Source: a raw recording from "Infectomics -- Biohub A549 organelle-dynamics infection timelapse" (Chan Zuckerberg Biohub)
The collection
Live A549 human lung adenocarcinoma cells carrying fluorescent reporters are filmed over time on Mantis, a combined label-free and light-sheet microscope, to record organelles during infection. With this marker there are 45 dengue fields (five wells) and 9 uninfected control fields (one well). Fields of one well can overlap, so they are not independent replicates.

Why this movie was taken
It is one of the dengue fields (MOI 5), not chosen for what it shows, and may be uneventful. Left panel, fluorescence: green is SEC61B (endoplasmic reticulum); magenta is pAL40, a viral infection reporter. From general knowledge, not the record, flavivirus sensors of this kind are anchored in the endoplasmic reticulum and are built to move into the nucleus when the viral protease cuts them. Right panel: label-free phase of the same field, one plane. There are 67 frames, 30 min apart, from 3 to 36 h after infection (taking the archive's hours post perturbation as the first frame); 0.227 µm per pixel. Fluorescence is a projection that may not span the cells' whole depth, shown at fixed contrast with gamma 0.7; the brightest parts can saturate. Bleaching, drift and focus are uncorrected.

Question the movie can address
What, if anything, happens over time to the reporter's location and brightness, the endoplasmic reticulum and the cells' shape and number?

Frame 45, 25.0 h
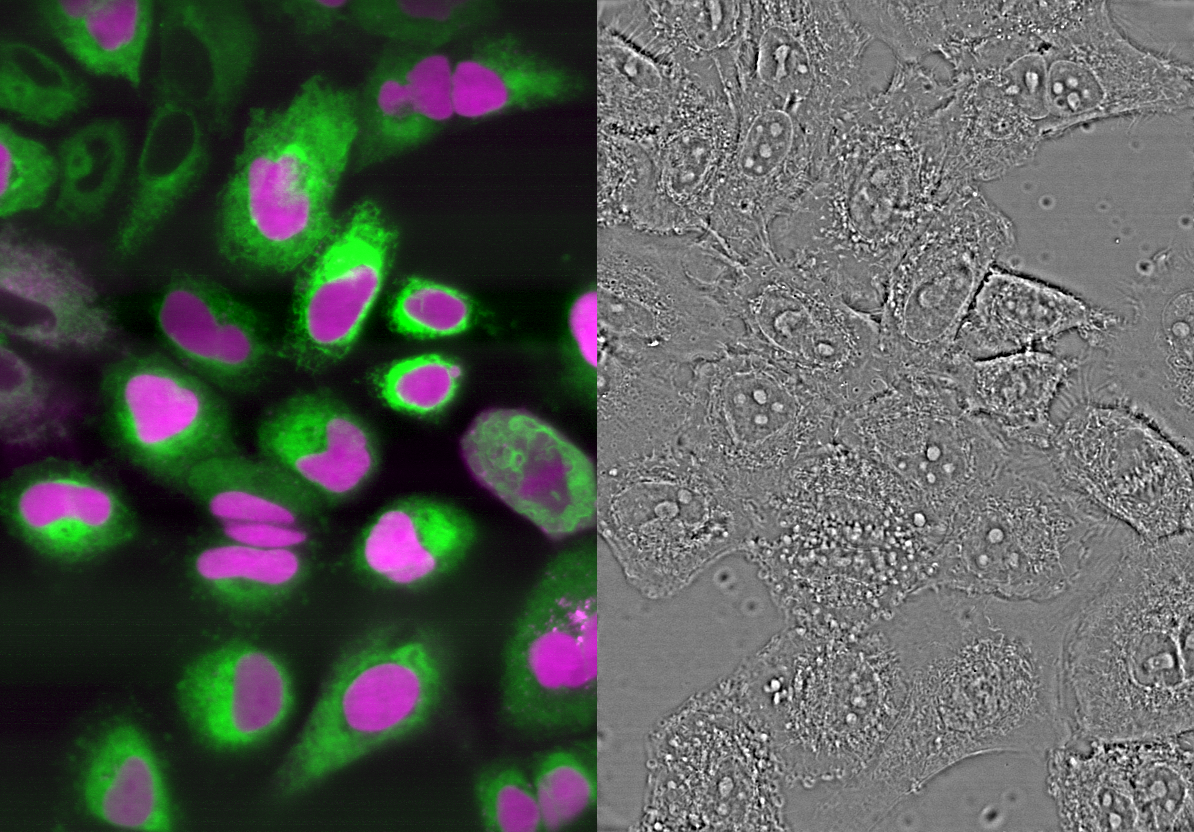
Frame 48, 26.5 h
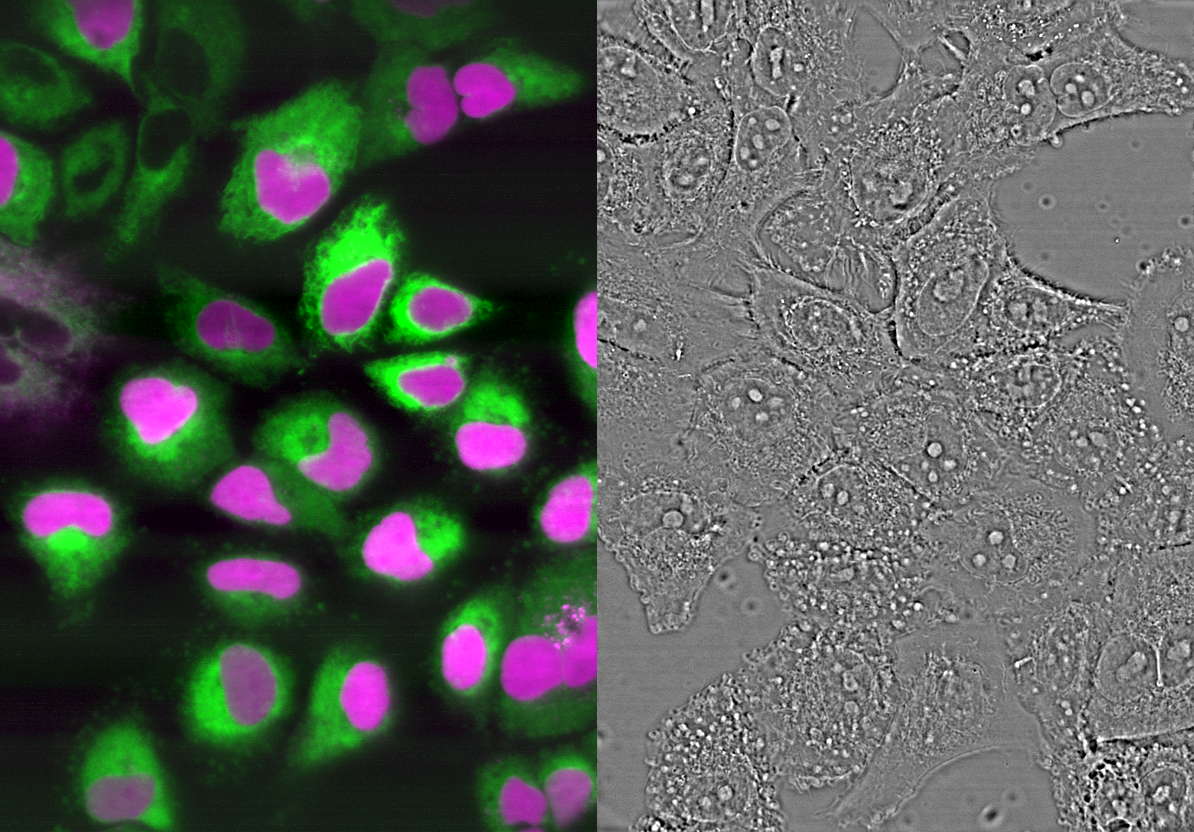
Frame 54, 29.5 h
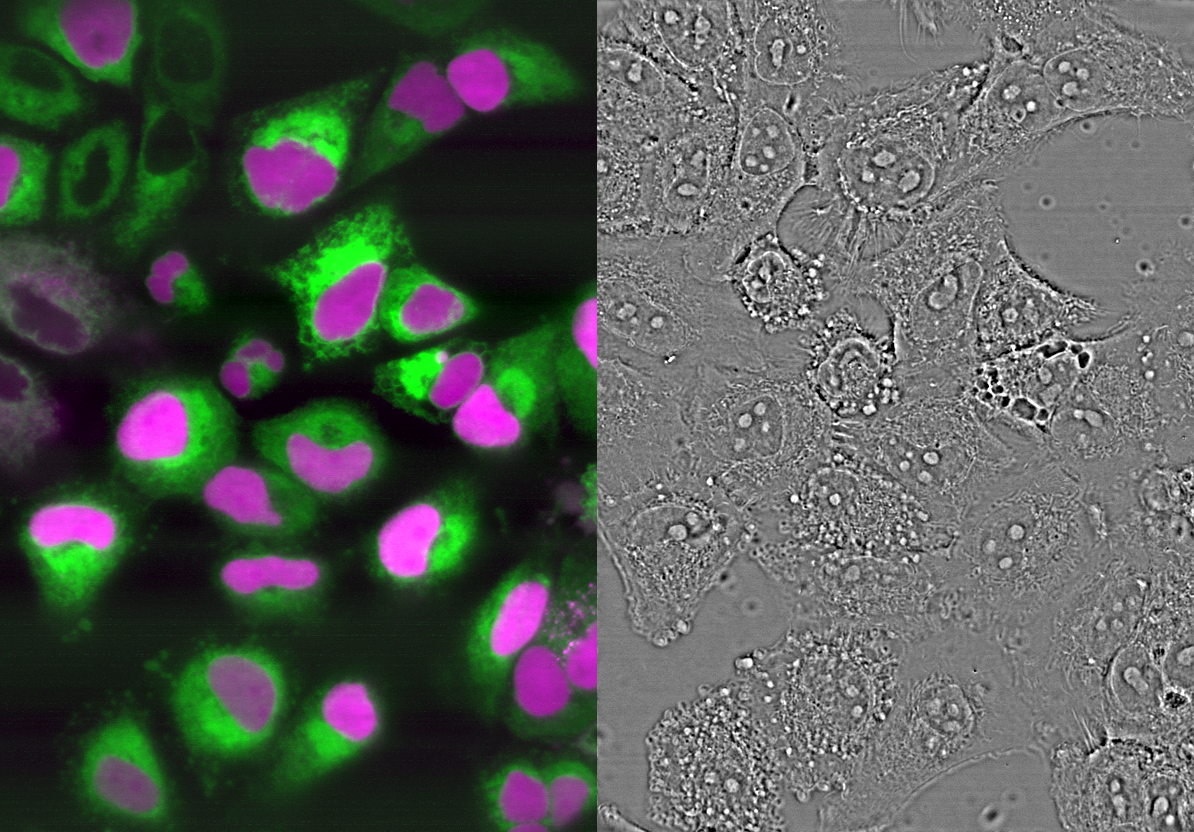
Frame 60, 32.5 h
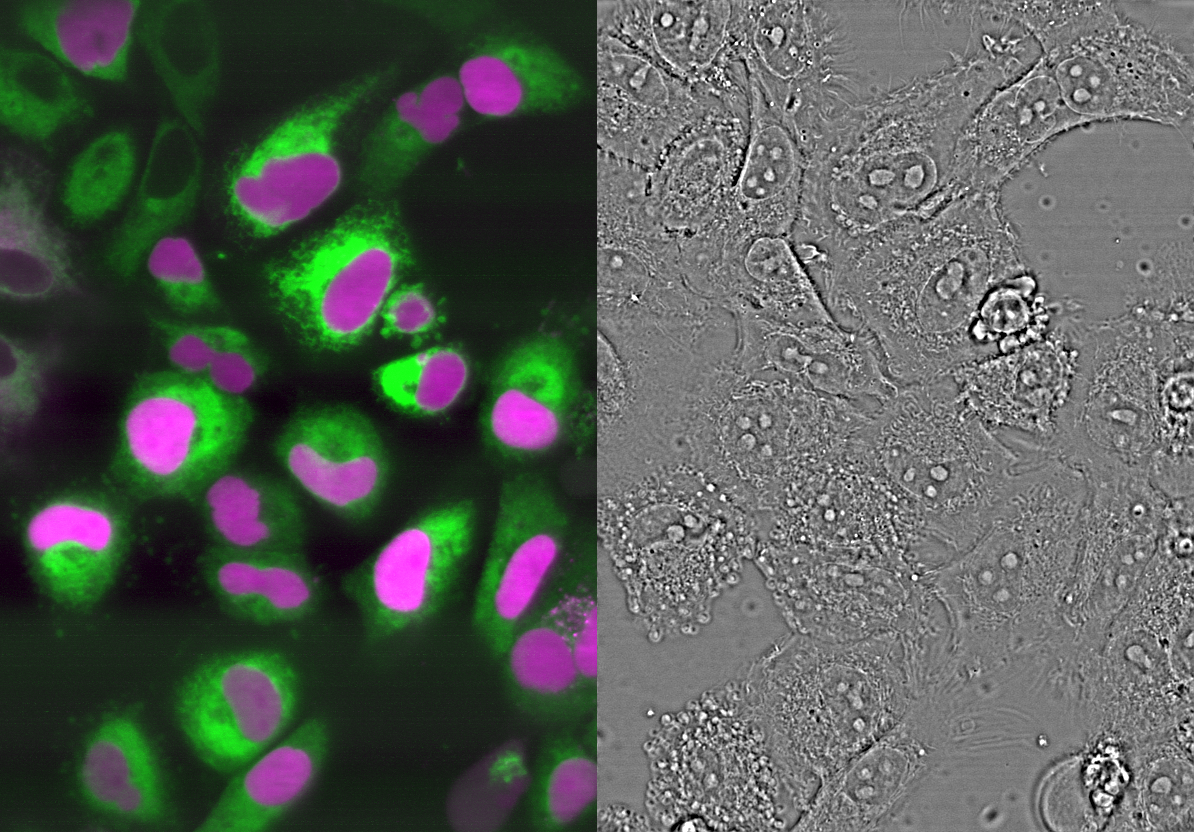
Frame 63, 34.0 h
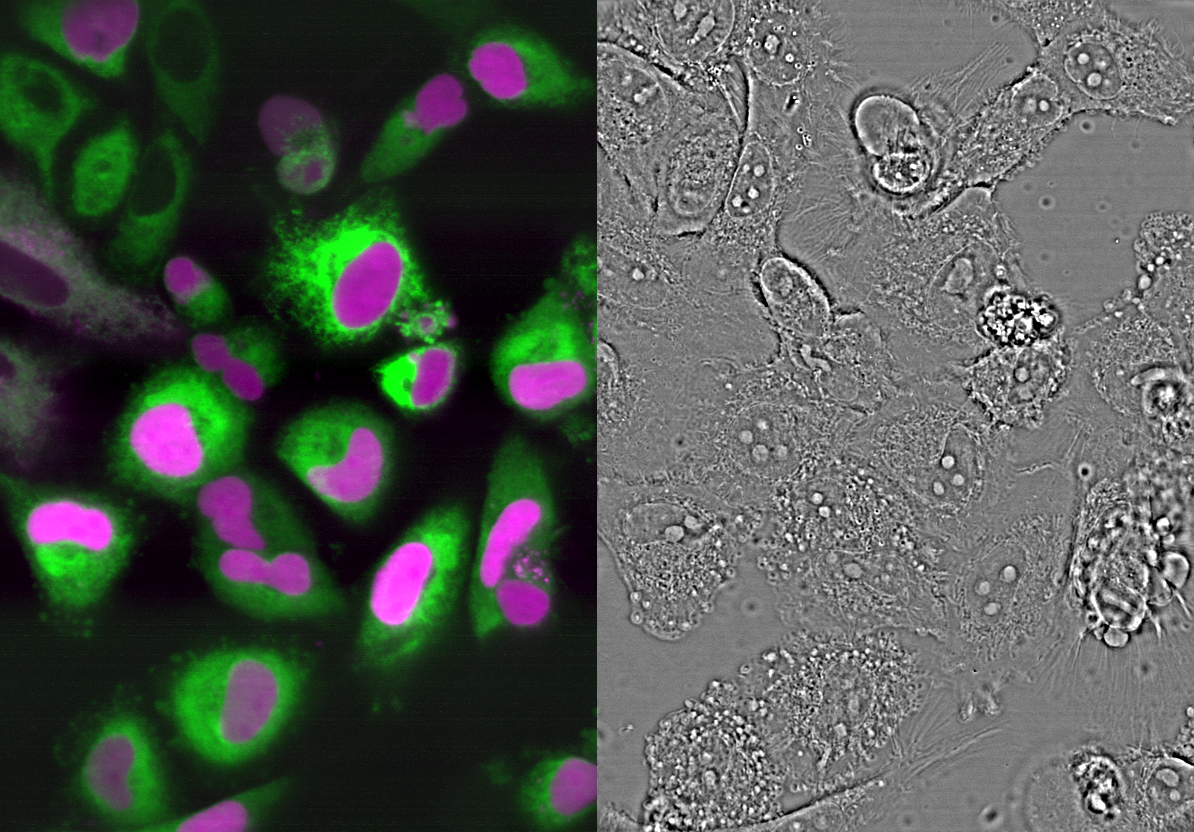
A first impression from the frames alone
Dense juxtanuclear ER hollows into a ring around a SEC61B-poor core, in the cup of the nucleus. Seen: from about 12 to 23 h the central cell's SEC61B forms a fairly even dense mass in the concavity of its nucleus. From about 24.5-25.5 h a dark core appears in that mass, and it is still visible around 33 h. The slow responder's daughter shows a similar SEC61B ring with a dark centre beside its nucleus at 27.5-29 h and again near 32.5-33 h, within hours of its birth. The notes describe the masses and nuclear cupping but not this core. Established: the centrosome and Golgi normally occupy such a juxtanuclear site and are poor in ER marker, and dengue builds perinuclear membranes from ER. Inference: the core could be an enlarged Golgi or centrosomal zone, a lipid or autophagic body, or a viral membrane compartment that excludes the translocon while displacing ER around it. Its late appearance in a mass that was previously filled favours something growing or being cleared there, but a change in cell height could unmask a normal Golgi zone.

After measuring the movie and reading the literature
Probably a known doughnut-shaped dengue compartment, seen live
In one dengue-infected lung cell, a dense clump of endoplasmic reticulum beside a dented nucleus came to look like a doughnut with a dim, 3-4 micrometre centre; this resembles a doughnut-shaped viral compartment already described, although uninfected cells can show a fainter version.

No viral, Golgi or centrosome marker and no image stack are available, so what fills the core is untested. What is seen is this.

The central cell's SEC61B-labelled endoplasmic reticulum (ER) forms a compact mass in the dent of its nucleus, filled from about 14.5 to 21 h. Holes are visible by 24.5-25 h. In 8 of 8 consecutive frames from 26.5 to 30 h there is an unsaturated ring with a core 2.9-3.8 um wide; contrast reached 41-47% in the sampled frames. Later it is granular and partial. The observation is real for this cell.

Several details differ from the first account. A small core was already present at 11.5-12 h. The core keeps some ER and has reporter puncta in and around it. The slow responder's daughter has a notch in a partly saturated mass, in 0 of 5 measured frames a closed ring; the clearer horseshoe is in a newborn neighbour.

Two B4 cells show rings in 10 of 10 measured frames and A3 shows weaker cored masses. In a shuffled set of 60 infected and 60 control crops, 12 of 13 clear calls were infected, but weak calls split five to four. Automatic counts did not discriminate, and an unmasked count at one frame gave about 7 rings in three dengue fields and 2 in three controls. Control rings have similar radius and lower contrast. The structure is therefore not specific to infection; a strong ring in dense ER seems commoner in infected fields, and all controls come from one well.

The best explanation is the toroidal viroplasm described for Zika and dengue serotype 2, with centrosome and Golgi at its core in Zika (PMC8699624). That paper leaves little new except a live time course. Perinuclear ER concentration is also known (PMC10754076; PMC9640912).

The projection could have produced part of this. Thresholded ER signal in the central cell halved between 26.5 and 28.5 h and later recovered, and a B4 cell looks cored, filled and cored again within two hours. Both favour a changing view of an ordinary Golgi zone. Against that as sole cause, nuclear area was steady and neighbouring masses stayed filled in the same frames. Phase shows no body filling the core. The idea that solid and toroidal compartments interconvert is therefore unlikely to be shown by these data.

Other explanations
1. Normal Golgi/centrosome zone exposed by spreading, rotation, focus or depth in the projection: about 30% as sole cause. For: control rings; early core at 11.5-12 h; in a B4 cell a cored mass at 30 h looks filled at 31 h and cored again at 32 h, too quick to favour a growing body; ER signal fell as the hole showed. Against: strong contrast (0.41-0.47) for 3.5 h; neighbours' masses stayed filled in the same frames, so not whole-field focus; nuclear area steady; 12 to 1 shuffled split.
2. Lipid droplet, vacuole or autophagic body: about 4%. Against: no filling refractile body in phase; granular interior. Peripheral sharp-walled vacuoles in the slow responder's daughter look different.
3. Saturation, noise or display: about 1% for the central cell; a real limit for the slow responder's daughter (up to 46% of rim saturated).
4. Post-mitotic Golgi reassembly: possible for the 11.5-12 h spot and the newborn neighbour; not for the central cell, 17 h after division.

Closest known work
Nearest: PMC8699624 (opened; passages only): ZIKV condenses ER into a toroidal juxtanuclear viroplasm (60% of infected SNB19 cells at 24 h) beside a bean-like nucleus, with centrosome, microtubules and Golgi at the core; DENV-2 forms similar toroids, mature at 48 h (Fig. 1g caption: calnexin and Env). Same: shape, place, nuclear dent, dengue. Differs: DENV shown in fixed astrocytoma cells; here one A549 cell is followed live with SEC61B. Left as new: only the live time course.
PMC10754076 (opened): live SIM of ZIKV ER clusters converging to perinuclear compartments; DENV likewise. No hollow core in passages read.
PMC9640912 (opened): ER-anchored protease reporter with live ER imaging in DENV; perinuclear ER signal rises with reporter. No ring in passages read.
PMC7708840, PMC3366941, PMC13517270: abstracts or their openings only; Zika ER matrices, early dengue ER expansion, Zika NS3-driven compartment.

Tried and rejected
Automatic hole count: dengue 74, 70, 79; control 127, 206, 86 at density >1.0; at >1.6, dengue 28, 34, 15 and control 29, 31, 24. Ring-score count: dengue 108, 95, 85; control 73, 98, 63; score >0.3: 56, 33, 32 against 28, 10, 19. Inspected hits were mostly gaps, nuclei and ER texture, so neither count settles the matter. The shuffled score had one rater, possible repeat cells and recognisable conditions; the frame-48 count was unmasked and approximate. Closed-hole depth drops to about zero when the rim opens (30.5-33 h), so those zeros do not prove filling. The spread-area measure could include a neighbour's ER and is not used as proof of flattening. A stack, viral stain or organelle marker test cannot be run.

